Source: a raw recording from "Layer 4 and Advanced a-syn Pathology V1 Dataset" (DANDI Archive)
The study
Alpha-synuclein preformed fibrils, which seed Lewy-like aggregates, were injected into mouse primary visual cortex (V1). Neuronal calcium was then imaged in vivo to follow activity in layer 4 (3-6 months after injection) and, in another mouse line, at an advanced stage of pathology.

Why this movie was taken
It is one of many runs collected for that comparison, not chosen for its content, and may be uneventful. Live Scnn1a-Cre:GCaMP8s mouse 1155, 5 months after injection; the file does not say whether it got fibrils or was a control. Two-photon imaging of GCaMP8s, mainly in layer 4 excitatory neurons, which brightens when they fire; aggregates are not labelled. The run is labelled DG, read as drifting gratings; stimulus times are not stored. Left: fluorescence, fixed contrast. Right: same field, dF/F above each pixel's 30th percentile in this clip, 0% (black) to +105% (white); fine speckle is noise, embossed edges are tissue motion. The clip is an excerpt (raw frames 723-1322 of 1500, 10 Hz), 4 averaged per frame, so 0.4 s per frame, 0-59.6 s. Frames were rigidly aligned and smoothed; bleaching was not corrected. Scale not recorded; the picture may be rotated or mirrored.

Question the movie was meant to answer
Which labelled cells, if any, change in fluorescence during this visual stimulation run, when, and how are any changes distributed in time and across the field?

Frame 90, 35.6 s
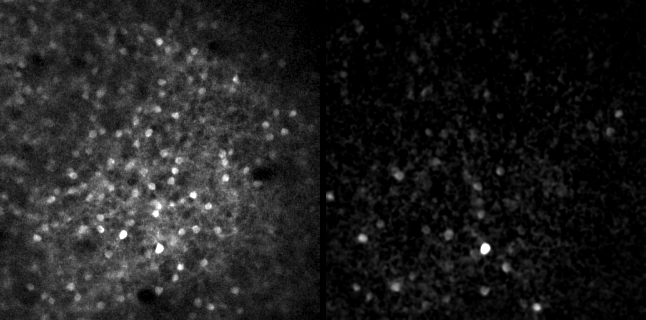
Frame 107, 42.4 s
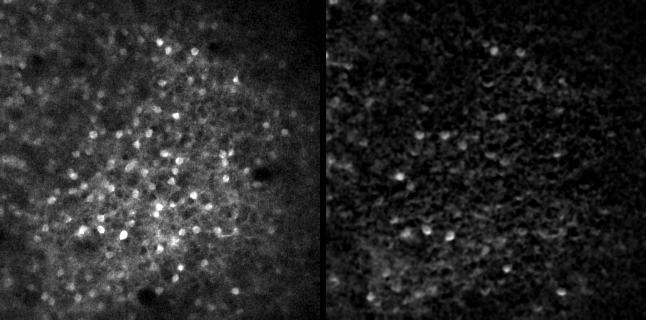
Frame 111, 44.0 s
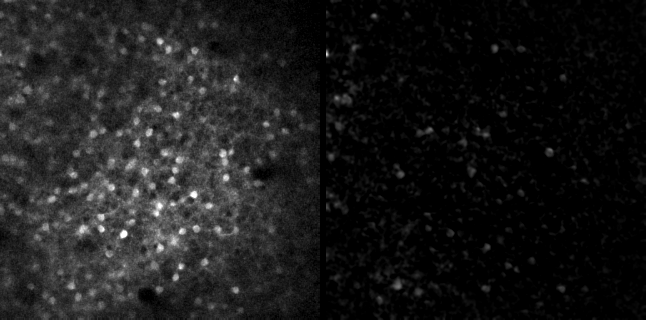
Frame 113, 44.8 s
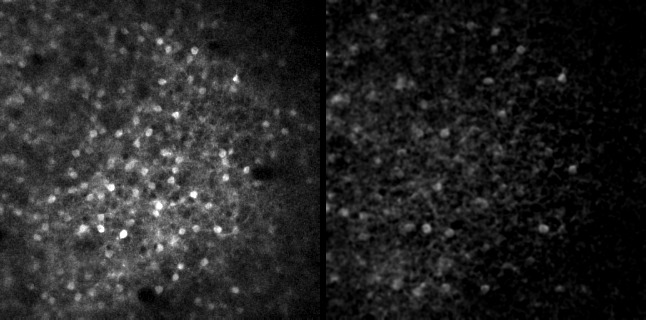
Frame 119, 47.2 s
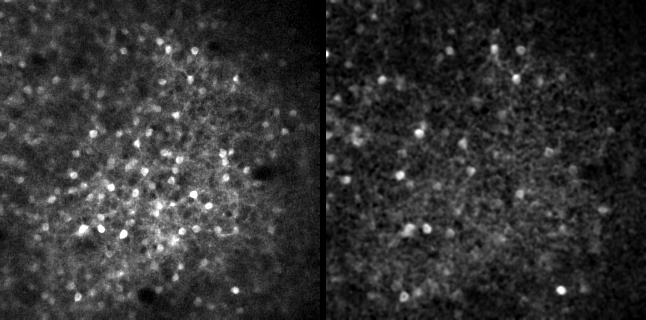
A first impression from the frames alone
A neuron with no clear response for the first 34 s is raised in almost every sampled frame from 35.6 to 56 s. The same soma position is raised at 35.6, 38.8, 42.4, 44.0, 47.2 (strongest), 48.0, 48.8, 50.8, 52.4, 54.4 and 56.0 s. It is weak at 40.8 and 45.6 s and doubtful at 37.2 s. It stays visible in several lulls when diffuse signal is gone. The notes treat these as separate responses, but together they look like a change of state lasting about 20 s and about five of the 4 s cycles, longer than the plateau called the longest. One preferred grating cannot explain this simply. Persistent tonic spiking, a slow arousal change, slow calcium handling, or drift that brings this cell into focus are all possible.

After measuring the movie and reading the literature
One visual neuron responds strongly for 20 seconds
One mouse visual-cortex neuron that had been almost silent brightened in six separate bursts over about 20 seconds, roughly in step with the 4-second rhythm of the whole field, and then faded; the cause is untested.

What would decide the cause cannot be run here: stimulus times, running, pupil, a z-stack and the remaining 900 raw frames are missing. One test also went partly against an activity reading. Slow changes in background structure account for 76% of this cell's variance (median cell 39%), and removing them removes its step [29,30].

The observation itself, one cell in one epoch, holds. A soma touching a dimmer neighbour is nearly flat for the first half of the clip, then bright for over 20 s [1,3]. Its mean dF/F goes from 0.04 in frames 1-86 to 0.48 in frames 90-141, never below 0.18 [3], whatever fraction of neuropil is subtracted [29]. It has the largest such step of 119 active cells [29]. Small bumps at 31 and 34 s precede it, and it fades rather than switches off [3].

A single change of state is only partly right. The epoch is six bursts, 3.2-4.8 s apart [29], growing to 47 s and then shrinking. They follow the distant field better than any shifted copy does, though over-subtraction nearly removes the margin and the cell's own peak is 0.23 Hz against 0.252 Hz for the field [11,14,29]. The field rhythm is near 0.25 Hz in four other-or-same-mouse grating runs including this one plus, less clearly, a motion-affected fifth, and not in the one spontaneous run [11]; that it is the stimulus is inferred. Decay of about 2 s between bursts is enough to hold the floor up, so tonic firing is not required [14].

Focus drift remains the main rival, at about 15%. Against it, the soma is already sharp before the epoch, the paced swing grows 4.4-fold while the floor grows 1.36-fold, the drift component lags by about 5 s and outlasts the cell, and three arbitrary slow curves already account for 65% of the trace [30].

I withdraw an ensemble claim. Thirty-two of 118 cells share the envelope, above a null maximum of 24-29, but only four do after structural components are removed, which is chance level [21,29].

Cells meeting a sustained-epoch criterion occur in all five other movies, at the surrogate rate in two of them [25,29]. The dataset processing is an unlikely cause: 0.4 s averaging cannot make a 20 s epoch, the display clips 0.09% of soma pixels, and the step is in the left panel, which uses no percentile baseline [3]. The 60 s excerpt does hide whether the epoch recurs.

Variable responses in V1 under gratings are known [27], as is state dependence in layer 4 [23]. Nothing links this cell to fibrils [2]. I score it as an ordinary case with an untested cause.

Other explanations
1. Focus drift as main cause (about 15%, raised from 8%). For: PC1 correlates 0.74-0.80 with the cell; PC1-3 absorb the step; components taken from pixels over 100 px away do nearly as well (R2 0.74) [25,29,30]. Against: the cell leads the drift component by about 5 s and fades before it, swing 4.4x against floor 1.36x, soma sharp beforehand, neighbour unchanged [3,30]. Non-cell pixels also hold neuropil signal, so these components are not pure focus. A z-stack is needed.

2. Gratings in order, so the envelope is a tuning curve (about 10%). For: six bursts with one smooth maximum. Against: adjacent-cycle population response vectors are not alike (lag-1 r -0.11; simulated ordered steps of 15, 22.5 and 30 degrees give +0.56, +0.34, +0.11 with strong rebounds) [17,21]. The simulation assumes clean tuning in all cells, so the test is optimistic; a 45 degree step gives a negative lag-1 and is excluded only by its missing rebound.

3. Tonic firing or a switched cell state (about 10%). For: raised floor. Against: deep falls, graded onset and fade, slow decay suffices [3,14].

4. Fibril-related calcium dysregulation (about 3%). No evidence; injection status unknown [2].

5. Neuropil or global brightening, bleaching (about 2%). Step survives every ring coefficient and removal of the field mean (0.40) [29].

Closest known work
Nearest: PMC7012453 (opened, passages [27]). Awake mouse V1 layer 2/3 under drifting gratings; single-trial responses vary strongly and are better predicted by co-varying neurons than by stimulus or running. Same: response size to a paced stimulus varies within one cell. Differs: layer 2/3, short time scale, no 20 s epoch in the passages read. Left as new: only one layer 4 example, without stimulus identity.

PMC5030095 (opened, passages [23]): locomotion raises responses to gratings, layer 4 excitatory cells included; running recorded there, not here.

PMC8397750 (opened, passages [28]): unstable gain of V1 response episodes, but across weeks and with natural movies.

PMC8643497 (opened, passages [20]): fibril-seeded mice have more frequent and larger S1 transients with unchanged decay; no such epoch in the passages read.

PMC11733020 (not opened, abstract in [26]): hyperexcitable aggregate-bearing motor cortex neurons.

PMC10060165 (opened, passages [22]): jGCaMP8s is the slow-decay member of its family.

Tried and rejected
- A flat state change: the trace is six bursts [3].
- A field-wide co-active group, which I first kept: lost after three structural components are removed (4 partners, null 97.5% 4; rank 108 of 119) [29]. Even before that the cell ranked only 11th for partners and the median cell had 19 [21].
- Uniqueness: other cells and movies meet the criterion, many at or near the surrogate rate [25,29].
- Ordered gratings: not supported, with an optimistic positive control [17,21].
- A global rise in stimulus gain: field cycle amplitude shows no step (20, 18, 10, 3, 11, 11, 20, 9, 13, 13 from 17.2 s) [14].
- Sorted rasters and pattern similarity over time were not used: the spontaneous run looks alike [11].
- Locating the cell in the other runs of this mouse failed [17].

